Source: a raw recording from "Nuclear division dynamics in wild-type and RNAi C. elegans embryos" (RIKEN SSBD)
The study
A collection of 3D time-lapse recordings of early C. elegans embryos, either wild type (N2) or with one gene silenced by RNAi, made to measure nuclear division dynamics.

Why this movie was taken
It is one recording of many, of one embryo after RNAi of T08A11.2; the record does not say what this gene does or how well it was silenced. Nobody chose it for what it shows, and it may be uneventful. Imaging is label-free DIC: there is no fluorescent marker, and grey levels are optical contrast. The six panels are six focal planes of the same embryo, 3.5 µm apart, in reading order, so a nucleus can pass from one panel to the next, and material between planes may be missed. Scale 0.158 µm per pixel. There are 180 frames, 40 s apart, from 0 to 119.3 min; time since fertilisation is not recorded and anterior is not marked. Each frame was shrunk and divided by its median brightness, so overall brightness changes cannot be interpreted. 23 frames are missing from this copy and are black; these are not events.

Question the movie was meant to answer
When and where do nuclei divide in an early embryo with this gene silenced, and does this differ from wild type?

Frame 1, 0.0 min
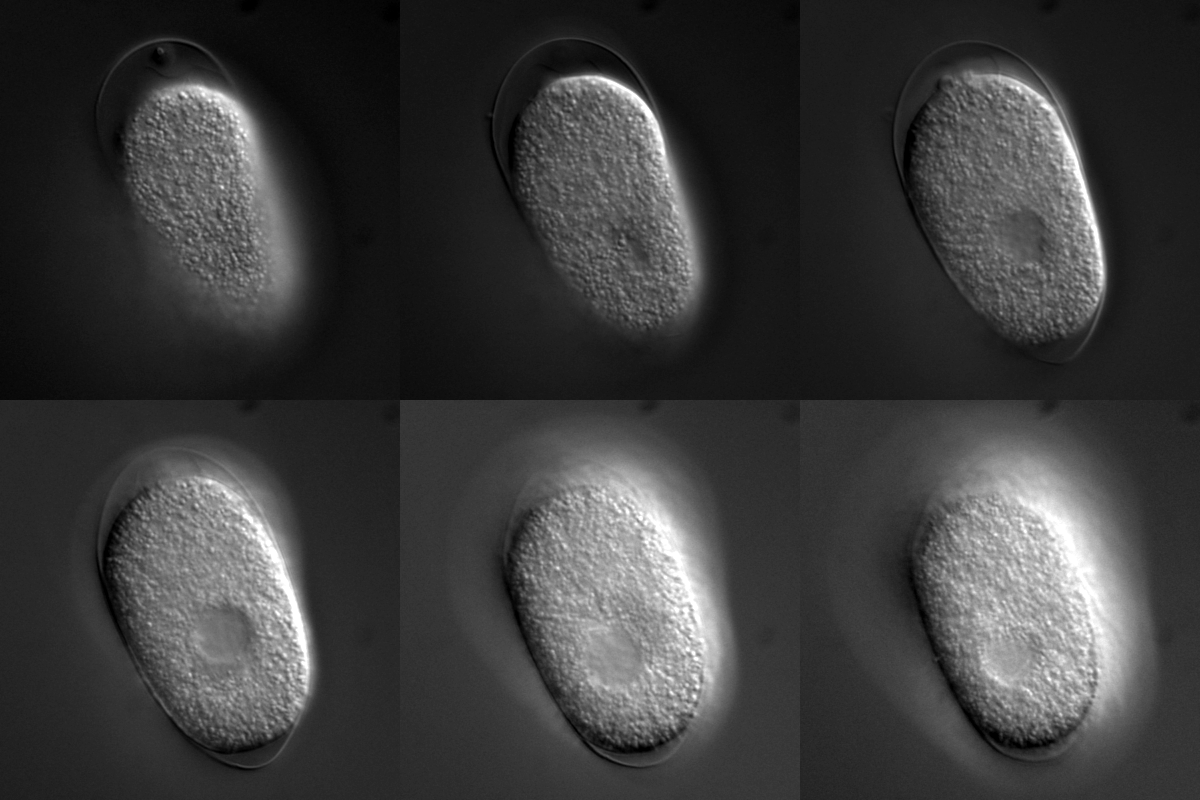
This is a C. elegans embryo still at the one-cell stage: a single cell packed with yolk granules fills most of its eggshell, with no cleavage furrow in any plane. DIC shows nuclei as smooth areas because they exclude those granules. In wild type, the sperm brings in the centrosomes and its position sets the posterior pole. The oocyte pronucleus then travels along microtubules to meet the sperm pronucleus, and the joined pair centres and rotates. The spindle is pulled toward the posterior, so the first division gives a larger AB and a smaller P1, which then divide at different times. The recording asks whether silencing T08A11.2 alters when or where these divisions happen.

Here the cell is in interphase or prophase, since a granule-free area with a distinct boundary persists through the middle and deeper planes, implying an intact nuclear envelope. It lies off centre and shifts slightly between planes over roughly 10 µm or more of depth, so it is probably two pronuclei stacked along the viewing axis, at or after meeting; a single large nucleus is not excluded. That position suggests the nearer end is posterior. A small body in the eggshell space at the opposite end could be a polar body, which would fit. Nothing yet reveals an RNAi effect.

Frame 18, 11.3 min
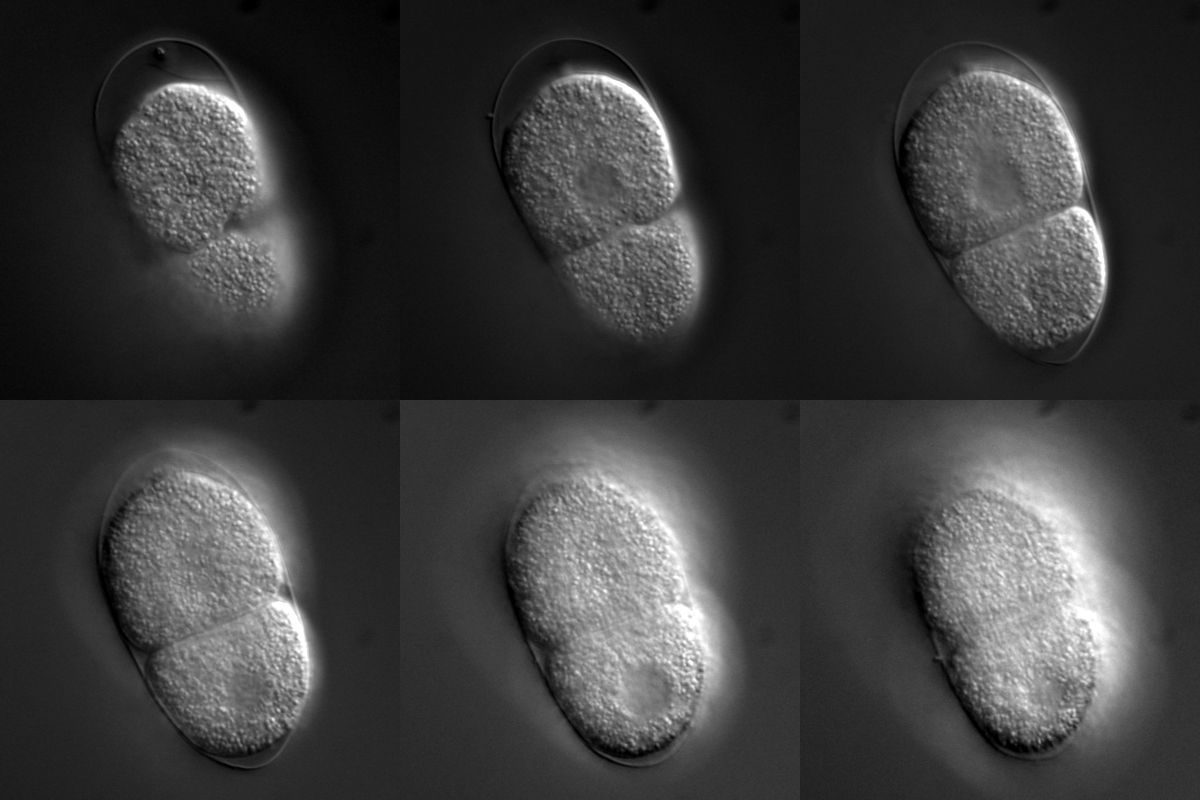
The zygote has completed its first mitosis and cytokinesis, giving two unequal cells, each with a re-formed nucleus. By 4.0 min the granule-free area had lost its sharp border and lay nearer the cell centre, so the nuclear envelope had probably broken down after centration. By 5.3 min two clear regions joined by a narrower zone lay along the long axis, consistent with spindle poles separating in anaphase, and one flank was slightly indented. By 9.3 min a complete membrane separated the daughters.

The larger cell lies at the polar-body end, as expected for AB, and the smaller, P1, at the end I called posterior, supporting that axis. In wild type, PAR polarity biases cortical dynein pulling on astral microtubules and displaces the spindle posteriorly; this outcome suggests that machinery works here. At 11.3 min the AB nucleus lies in shallower planes than the P1 nucleus, probably from spindle tilt or later movement. Both cells are in interphase or early prophase, with no obvious RNAi defect.

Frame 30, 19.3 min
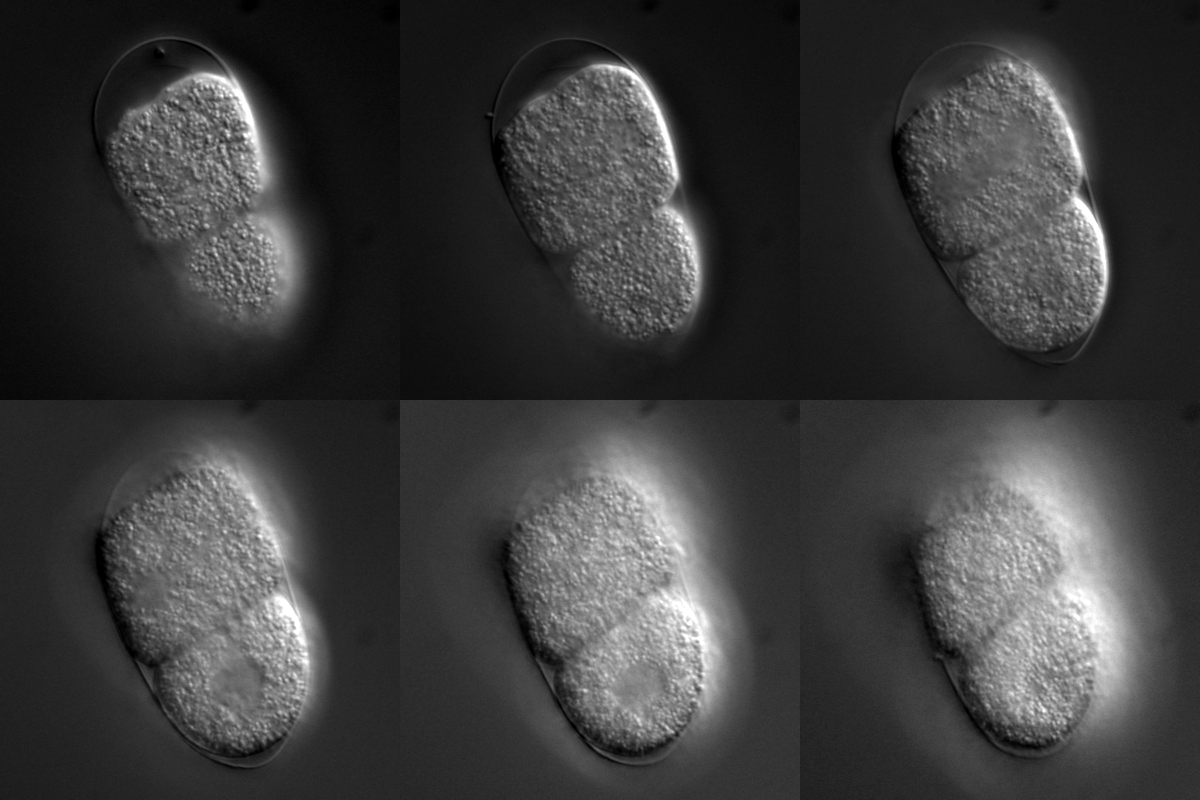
AB has entered mitosis ahead of P1, so the two daughters now run on different cell-cycle clocks. Both nuclei first enlarged. AB's re-formed close to the new boundary with P1, then moved about 4–5 µm forward and was central by 14.0 min; P1's became central by about 16.7 min. AB's nucleus lost its crisp border around 16.7 min, suggesting envelope breakdown. By 19.3 min its clear area is drawn out obliquely across the cell, with another clear patch on the opposite side one plane deeper. AB is also angular and stretched, so it is probably in anaphase with a tilted spindle; no completed cleavage is visible.

P1 still holds a compact nucleus, although by 19.3 min it looks smaller and less crisp, consistent with late prophase. In wild type, AB leads by about two minutes because PAR polarity gives it more PLK-1 and CDC-25 and because P1's DNA-replication checkpoint delays it more. The order here is normal, but the lag cannot be measured until P1 divides. AB's roughly transverse spindle is also expected; P1's orientation is not yet readable.

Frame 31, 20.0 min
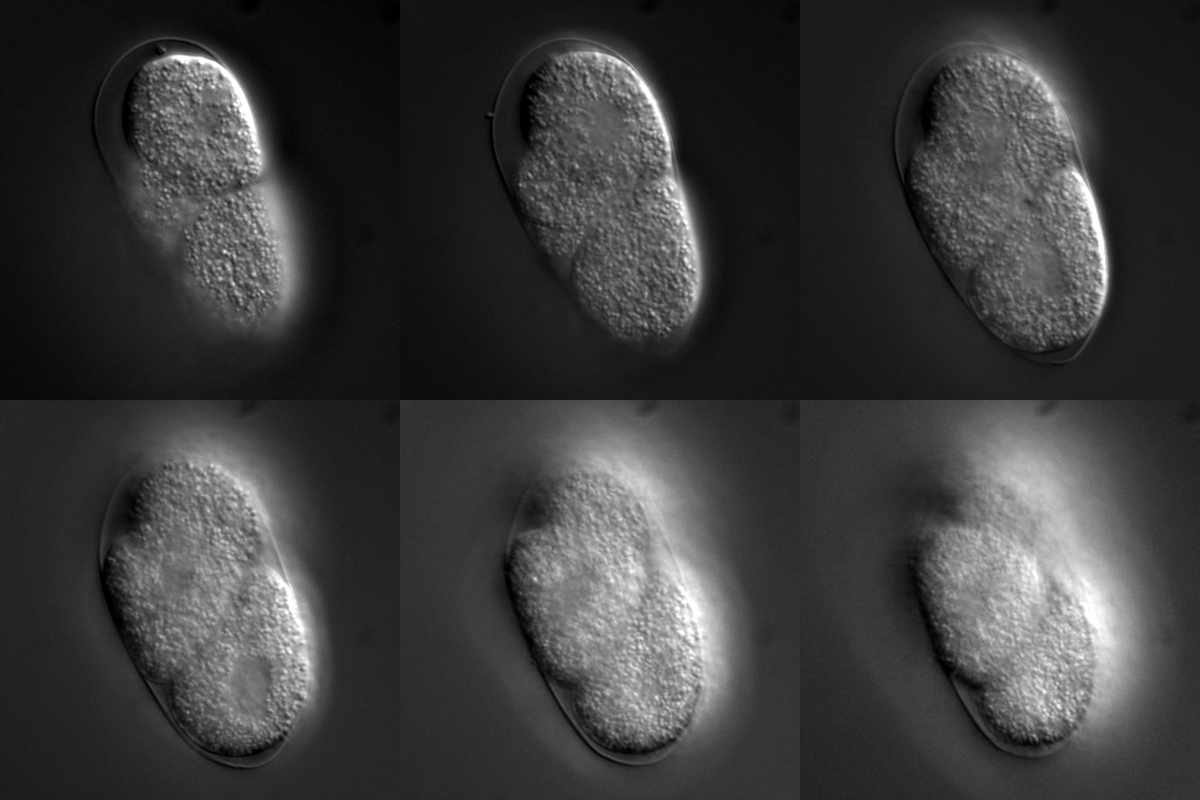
AB is now in late anaphase with cytokinesis under way, and within 40 s its division has skewed along the embryo's long axis. A rounded anterior lobe fills the shallow planes, while a second lobe bulges along one flank in the deeper planes, with a notch between them. Clear areas lie in both lobes, fitting separating spindle poles and chromosomes. I see no continuous membrane between the lobes, so the furrow is probably still closing.

In wild type, the elongating AB spindle outgrows the egg's width, and the confining shell, together with cortical flows, helps tilt it. The anterior lobe is therefore probably the future ABa and the other ABp, whose side would become dorsal.

P1 has lengthened and slid forward along the flank opposite the presumptive ABp. Its clear area is now oval, soft-edged and about one plane shallower, drawn out along the embryo's long axis. P1's envelope has therefore probably broken down and a longitudinal spindle is forming, though DIC does not show the spindle itself. P1 still lags AB, with no obvious RNAi defect.

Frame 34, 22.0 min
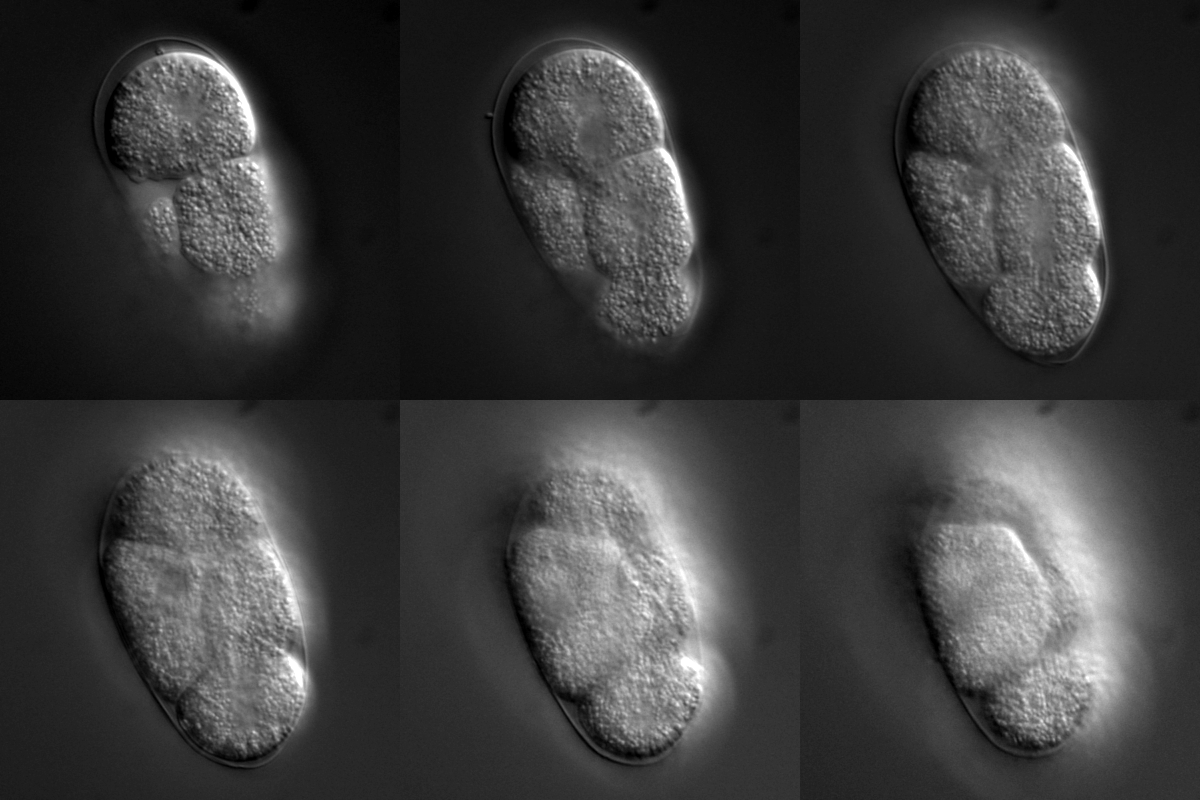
P1 has now divided along the embryo's long axis, and the embryo is reaching the four-cell arrangement. AB's furrow closed first: by 20.7 min a boundary separates ABa from ABp. P1's granule-free zone lengthened along that axis by 21.3 min, consistent with anaphase, and by 22.0 min a deep furrow cuts off a small posterior P2 from a larger EMS. I cannot confirm that this furrow has closed in every plane.

This division is unequal, as in wild type, where PAR polarity shifts P1's spindle posteriorly. P1 trails AB by roughly two minutes, judged by anaphase, so the normal lag is also present within the 40 s sampling; wild-type embryos recorded the same way show about the same gap.

ABa has rounded up, with a small clear area that is probably its re-forming nucleus. EMS lies alongside ABp and touches ABa, supporting the dorsal–ventral assignment. No RNAi defect is evident.

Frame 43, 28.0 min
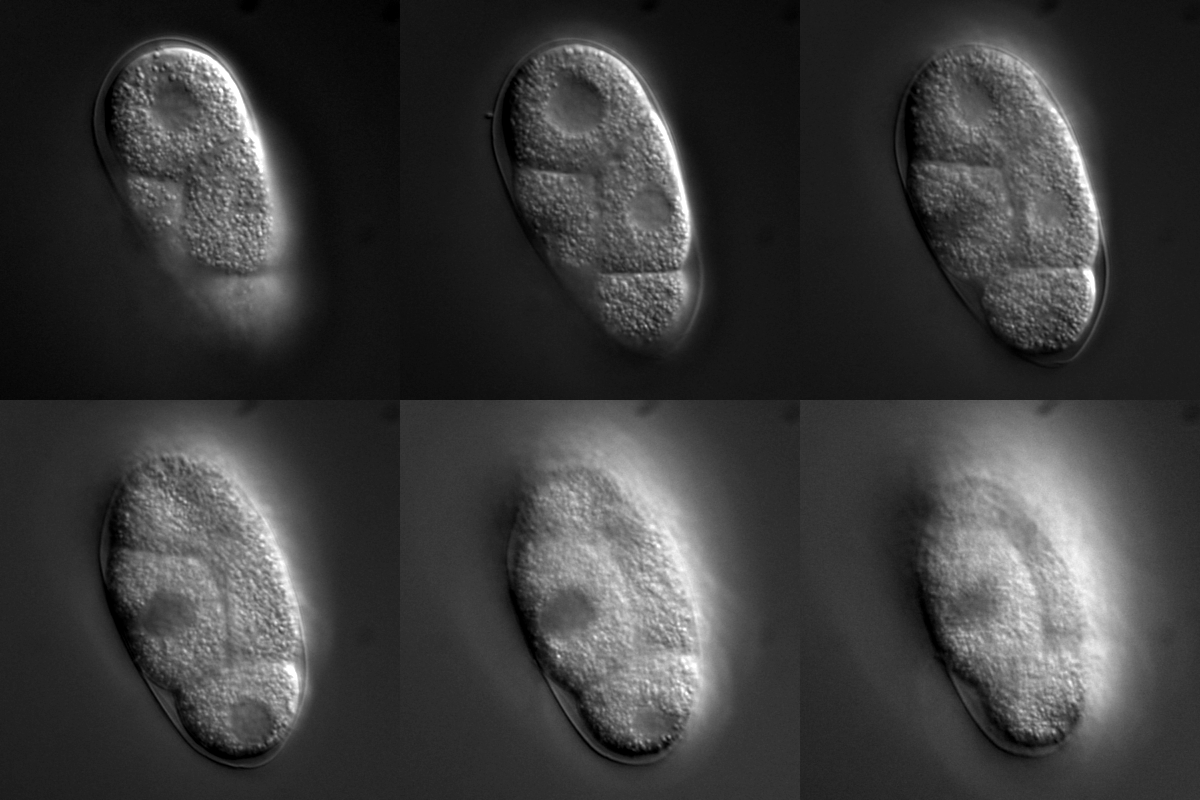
The embryo has settled into the four-cell stage, and all four cells have re-entered interphase. P2's cytokinesis is complete: by 22.7 min an unbroken boundary separates it from EMS, and it straightens as the two cells press together. ABa also loses its rounded shape. The notch between ABa and EMS fills in as cortical tension relaxes after mitosis, and adhesion, probably cadherin-based, broadens the contacts inside the tight shell.

Nuclear envelopes have re-formed, and nuclear import is probably swelling the nuclei. ABa's clear area grows steadily from 24.0 min, and bordered nuclei are evident in ABp and P2 by 25.3 min and in EMS soon after. At 28.0 min ABa's and ABp's nuclei look largest, fitting their larger cells and head start; none has visibly lost its envelope.

P2 abuts EMS and appears to touch ABp in deeper planes. In wild type, such contacts carry Wnt signals to EMS and Notch signals to ABp, though DIC cannot show signalling. No RNAi defect is evident.

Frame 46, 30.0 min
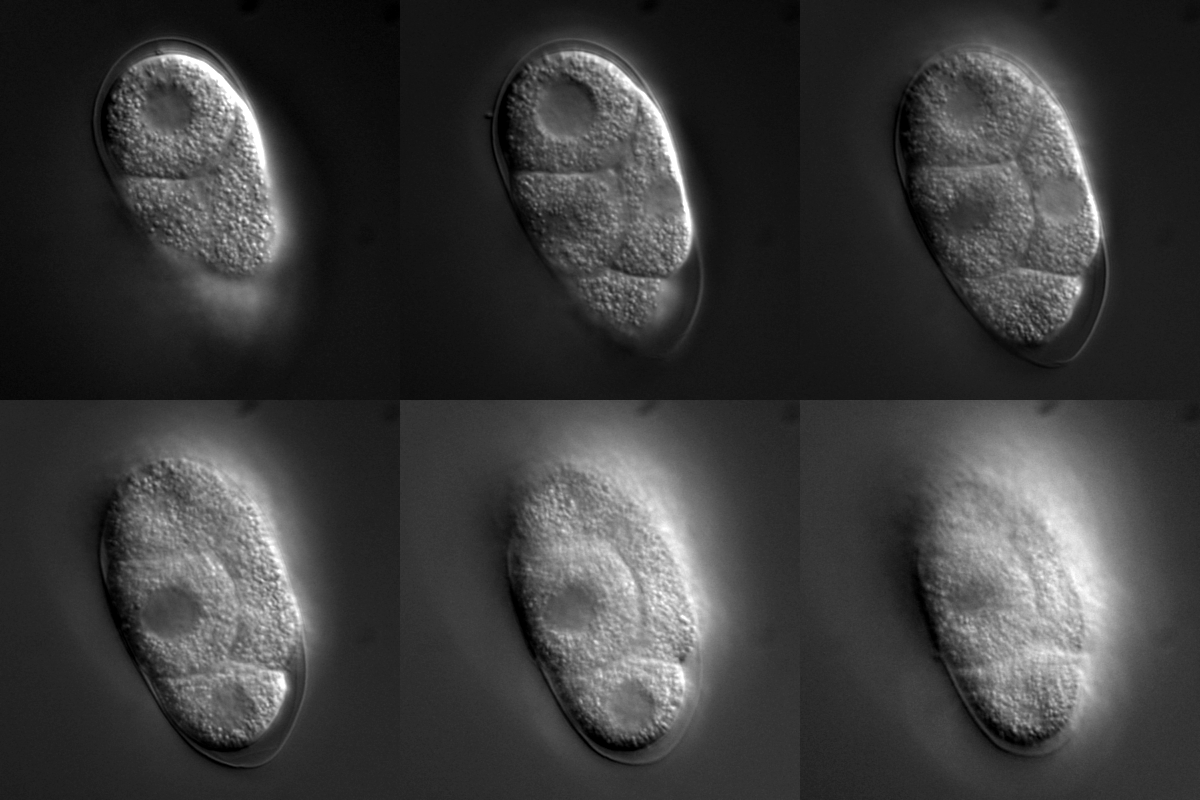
The four cells are repacking without dividing. Over two minutes P2 slides under EMS toward ABp: the notch beneath ABp closes, while a fluid-filled space opens between P2 and the shell on the ventral, EMS side. P2's nucleus becomes sharpest one plane deeper, and EMS's nucleus also sinks, fading from the second plane and sharpening in the third. ABp's nucleus goes the other way and becomes visible about a plane shallower. ABp and EMS are therefore more nearly level, suggesting a slight roll of these cells plus sliding. Spreading contacts and cortical tension inside the rigid shell are probably driving this toward a more regular diamond, with clearer, curved ABa–ABp and ABp–EMS borders.

P2 still touches both EMS and ABp, and its contact with ABp, previously seen only in middle and deeper planes, now reaches a shallower one. So the geometry needed for P2's signals to both neighbours is preserved.

All four nuclei still exclude granules, with no spindle-like elongation, so none shows evidence of mitosis. No RNAi defect is evident.

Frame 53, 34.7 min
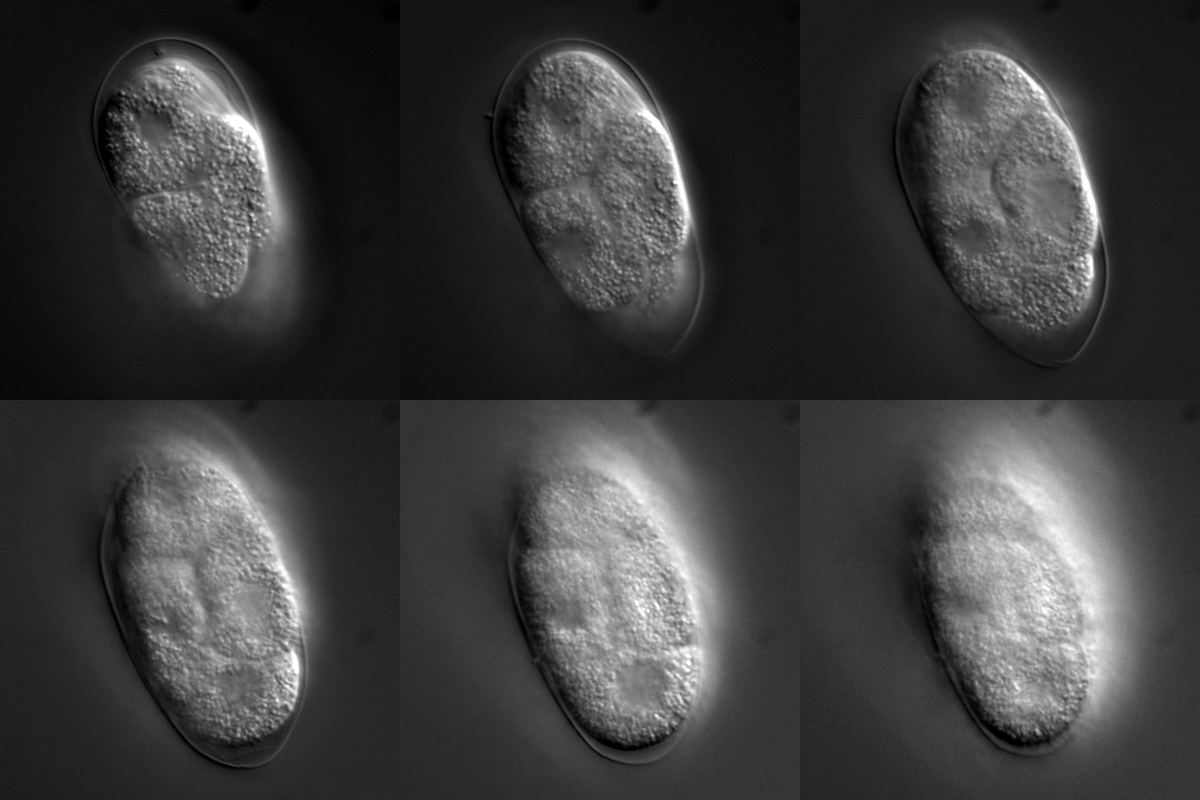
ABa and its sister ABp have gone through mitosis almost together, while EMS lags and P2 still holds a bordered nucleus. By 31.3 min the AB nuclei are losing their crisp outlines, consistent with envelope breakdown. By 33.3–34.7 min small clear areas lie in both shallow and deeper planes of each AB territory, probably separated spindle poles or re-forming daughter nuclei. The spindles therefore probably run along the viewing axis, so the new membranes would be nearly face-on; completed cleavage is not certain.

EMS's nucleus stays rounded through 32.0 min, is broader by 33.3 min, and is soft-edged at 34.7 min, when the whole cell has rounded up, suggesting mitotic entry after the AB cells, as expected.

The shallow AB material shifts posteriorly, leaving a gap at the anterior shell. In wild type, chiral cortical flows skew the dividing ABa and ABp by about 20° (PMC7394549), which gives the embryo its left–right asymmetry; this may be that skew. The AB–EMS–P2 order looks normal.

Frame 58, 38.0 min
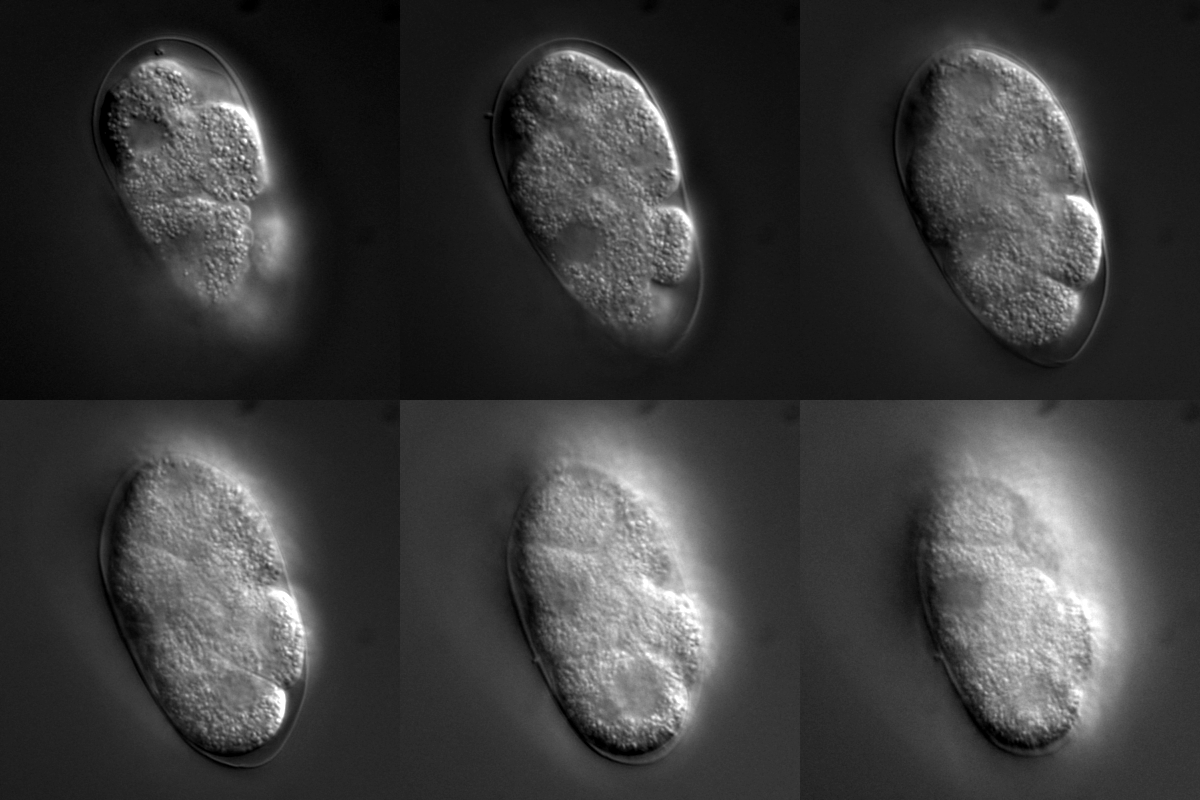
EMS is now dividing, several minutes after the AB daughters and before P2, so the AB–EMS–P2 order is confirmed. Its broad clear area loses definition by 36.0 min, fitting envelope breakdown and spindle assembly. The ventral flank begins to notch by 37.3 min and is deeply furrowed 40 s later. The rounded posterior lobe against P2 should become E, and the anterior part MS; the furrow has probably not closed everywhere.

The cleavage cuts across the long axis, implying a largely anterior–posterior spindle. In wild type, Wnt and MES-1/SRC-1 signals from P2 orient this spindle, and Wnt helps specify E as endoderm, so the geometry fits working signalling without proving it.

Bordered or compact nuclei now lie in shallow and deep planes of both AB territories, with none obvious between. This strengthens the case for AB divisions along the viewing axis. P2 keeps a large, round, bordered nucleus, so it is still in interphase or prophase. No RNAi defect is evident.

